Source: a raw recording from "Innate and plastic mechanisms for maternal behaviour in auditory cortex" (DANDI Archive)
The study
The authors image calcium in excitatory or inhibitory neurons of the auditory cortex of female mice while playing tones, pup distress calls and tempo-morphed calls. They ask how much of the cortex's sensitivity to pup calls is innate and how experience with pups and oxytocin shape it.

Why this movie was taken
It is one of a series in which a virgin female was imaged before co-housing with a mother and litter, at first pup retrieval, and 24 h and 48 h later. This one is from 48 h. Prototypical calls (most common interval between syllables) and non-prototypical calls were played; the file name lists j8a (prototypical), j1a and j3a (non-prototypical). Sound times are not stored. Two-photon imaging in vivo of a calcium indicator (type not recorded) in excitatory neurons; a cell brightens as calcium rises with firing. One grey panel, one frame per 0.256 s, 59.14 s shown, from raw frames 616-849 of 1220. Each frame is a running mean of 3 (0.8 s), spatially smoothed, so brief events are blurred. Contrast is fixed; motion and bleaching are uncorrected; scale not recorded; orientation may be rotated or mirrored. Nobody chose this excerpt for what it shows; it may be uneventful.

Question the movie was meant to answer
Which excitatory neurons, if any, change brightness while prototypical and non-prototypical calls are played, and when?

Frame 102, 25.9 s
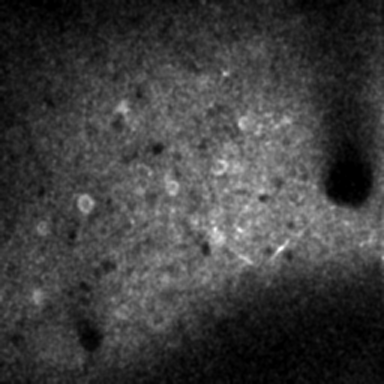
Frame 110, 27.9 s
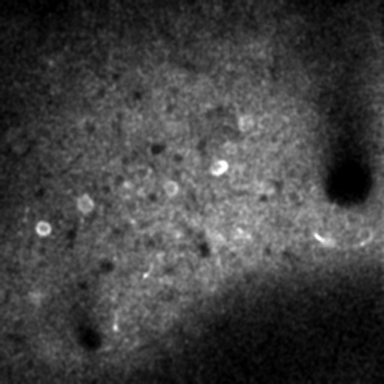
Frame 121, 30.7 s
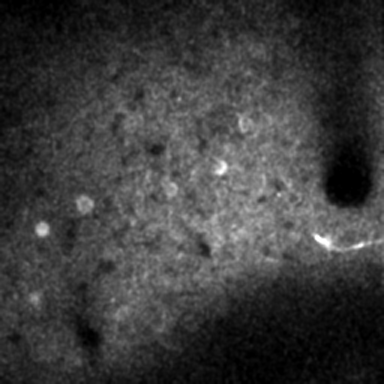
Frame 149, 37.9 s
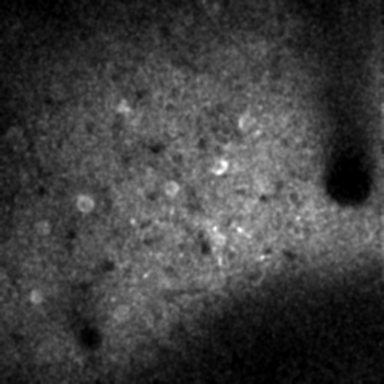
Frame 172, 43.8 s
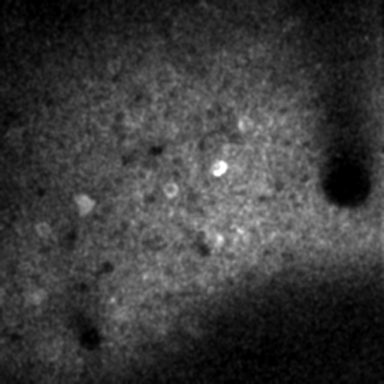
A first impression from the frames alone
The same scattered set of sites appears to light twice, in similar order, about 12 s apart, each time as the central neuron turns on. Seen: at 25.3-25.9 s the soma-like patch and two compact spots below the central neuron are bright together. By 26.9 s the central soma is intense and a short process nearer the smaller vessel has lit. At 37.9 s the same patch and the same two spots are bright again as the central soma recovers, and by 38.7 s the short process is lit again at almost the same place. At 48.9 s that process and one of the two spots recur once more. The notes record the pieces separately and do not link the two episodes. Known: cortical ensembles can repeat spontaneously or with a repeated stimulus. Inference: this could be one assembly re-engaged, possibly by a repeated sound or slow state cycle. The match was found by eye in selected frames, so other recurrences or misses may have been overlooked.

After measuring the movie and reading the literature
Scattered sites overlap twice; fixed sequence not shown
In a minute of mouse auditory cortex imaging, one cell-like patch and one nearby spot brightened together on two occasions 12 seconds apart and two other sites joined weakly, but each site also lit without the full set, the order did not repeat, and the set did not reappear in the two other recordings of this mouse that were checked.

A fixed, ordered repeat is not supported, and the test that would reveal a cause, alignment to sounds, cannot be run because sound times are not stored.

What is seen: a soma-like patch gives two calcium-like transients, at frames 101 and 150, and a small spot below the central neuron peaks at 103 and 150. Thus two of four non-central sites recur clearly. The second spot and the process join weakly: the process reaches 8.9 MAD in the first episode and 2.6 in the second. The central neuron climbs in both, but these are two of nine detected rises.

The sites do not act as a unit. Only two of five patch events include the left spot; the right spot is strongest at 162 and the process at 194. The process trails the patch by six frames and then by one, which the three-frame averaging cannot resolve. Across nine shared sites, onset order is uncorrelated (Spearman 0.28, p=0.47).

Is the overlap more than chance? Results are mixed. Searching 59 sites and all window pairs, this pair is best in one setting, but seven shared sites arise in shifted data too (p=0.07-0.09, or 0.10-0.12 preserving population rate), and it is best in only 3 of 36 settings. Against my reading, 6 of 58 other sites fire near both patch onsets (rate-preserving p=0.03), and synchrony variance exceeds chance (p=0.001). However, 7-22% of equally spaced moments do as well, and these moments were chosen because they coincided. The same bias affects the reader's own sites (p=0.012). The movie is therefore coordinated above chance; this repeat specifically is not established. The search detects repetition: its unmerged best pairs coincide with a branching arbor that visibly lights several times.

The field was re-found in two other sessions of this mouse. The three- or four-site event appeared in neither; at 24 h the patch gave a large transient alone. The focal plane may differ, so this is moderate evidence. At baseline the patch and spot coincide at noise-level amplitude (p=0.006). Among five movies, one from another mouse shows excess repetition (rate-preserving p=0.033).

Brain shifts lie near both episodes, but not more than chance allows.

The nearest opened work describes variable but coordinated ensembles in awake auditory cortex (PMC6737089). The source paper could not be read. I infer overlapping busy moments (60%), with shared drive next (27%). The cause is untested, and the excerpt of 232 of 1220 frames is too short to give a base rate.

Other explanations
(1) Shared drive by repeated sound or slow state recruits a loose, overlapping set (about 27%). For: seeded test and synchrony variance; frame mean high near both episodes. Against: no clear neuropil period (autocorrelation at most 0.21); central rises at 32 and 66 lack the set. The decisive test, alignment to sounds, cannot be run: no sound times.
(2) Fixed assembly re-engaged in order (about 4%). For: selection-biased joint test. Against: order, solo events, 0 of 2 sessions.
(3) Brain motion or z-shift causes the brightening (about 6%). For: shifts of about 1 px near frames 98 and 144, close to both patch rises; 5 of 6 patch events follow a shift extremum within 6 frames. Against: 59% expected by chance; other shifts (122, 175) bring no patch event; transient shape. z-displacement itself cannot be measured from one plane. Small structures do flicker with z-shift (PMC7318612).
(4) Patch and left spot are parts of one neuron (about 3%). For: r=0.49. Against: r=-0.03 and 0.00 in the other sessions, solo events.

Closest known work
Nearest opened: PMC6737089 (passages): awake mouse A1 two-photon ensembles, highly variable in size, with temporal structure beyond shuffled data. Same area, method and kind of coordination; differs: ensemble sizes, no fixed sequence.
PMC8376248 (opened, passages): recurring coactive ensembles in visual cortex versus shuffles; differs in area, somata, longer data.
PMC12866753 (opened, passages): auditory cortex mixes desynchronised activity and population bursts.
PMC4697675 (opened): meeting abstract, few discrete response states in auditory cortex.
PMC7318612 (opened, passages): z-motion and bouton brightness; rival only.
PMC8387235 (opened, passages): related co-housing study with photometry.
PMC12685297 (not opened, opening in search): repeated sounds activate differing ensembles.
Left as new: nothing established; at most the identity of this site set.

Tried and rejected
Neuropil rhythm: none clear. Unmerged ROI repeats, p<0.01: best window pairs coincide with one branching arbor counted many times. Claimed windows by cosine similarity: 0.17, not unusual (p=0.14). Site-specific joint test: selection-biased. Motion-triggered patch events: 83% versus 59% by chance, six events. Same-mouse sessions: at baseline patch-left spot joint windows gave p=0.006 (4 episodes) and patch-process r=0.22, p=0.014, but patch and left spot peak at only 3.1 MAD there with r=0.00 and no three-site event; at 24 h nothing. Frames 1-33 were left out of shuffle tests because of up to 4 px motion. Saturation at most 0.15% of pixels; no duplicated frames. Projection, averaging, excerpt: no projection was used; the 3-frame mean cannot create a recurrence but broadens coincidences and hides order at one frame; the 232-of-1220-frame excerpt cannot give a base rate, so a two-episode match may be an accident of the excerpt.

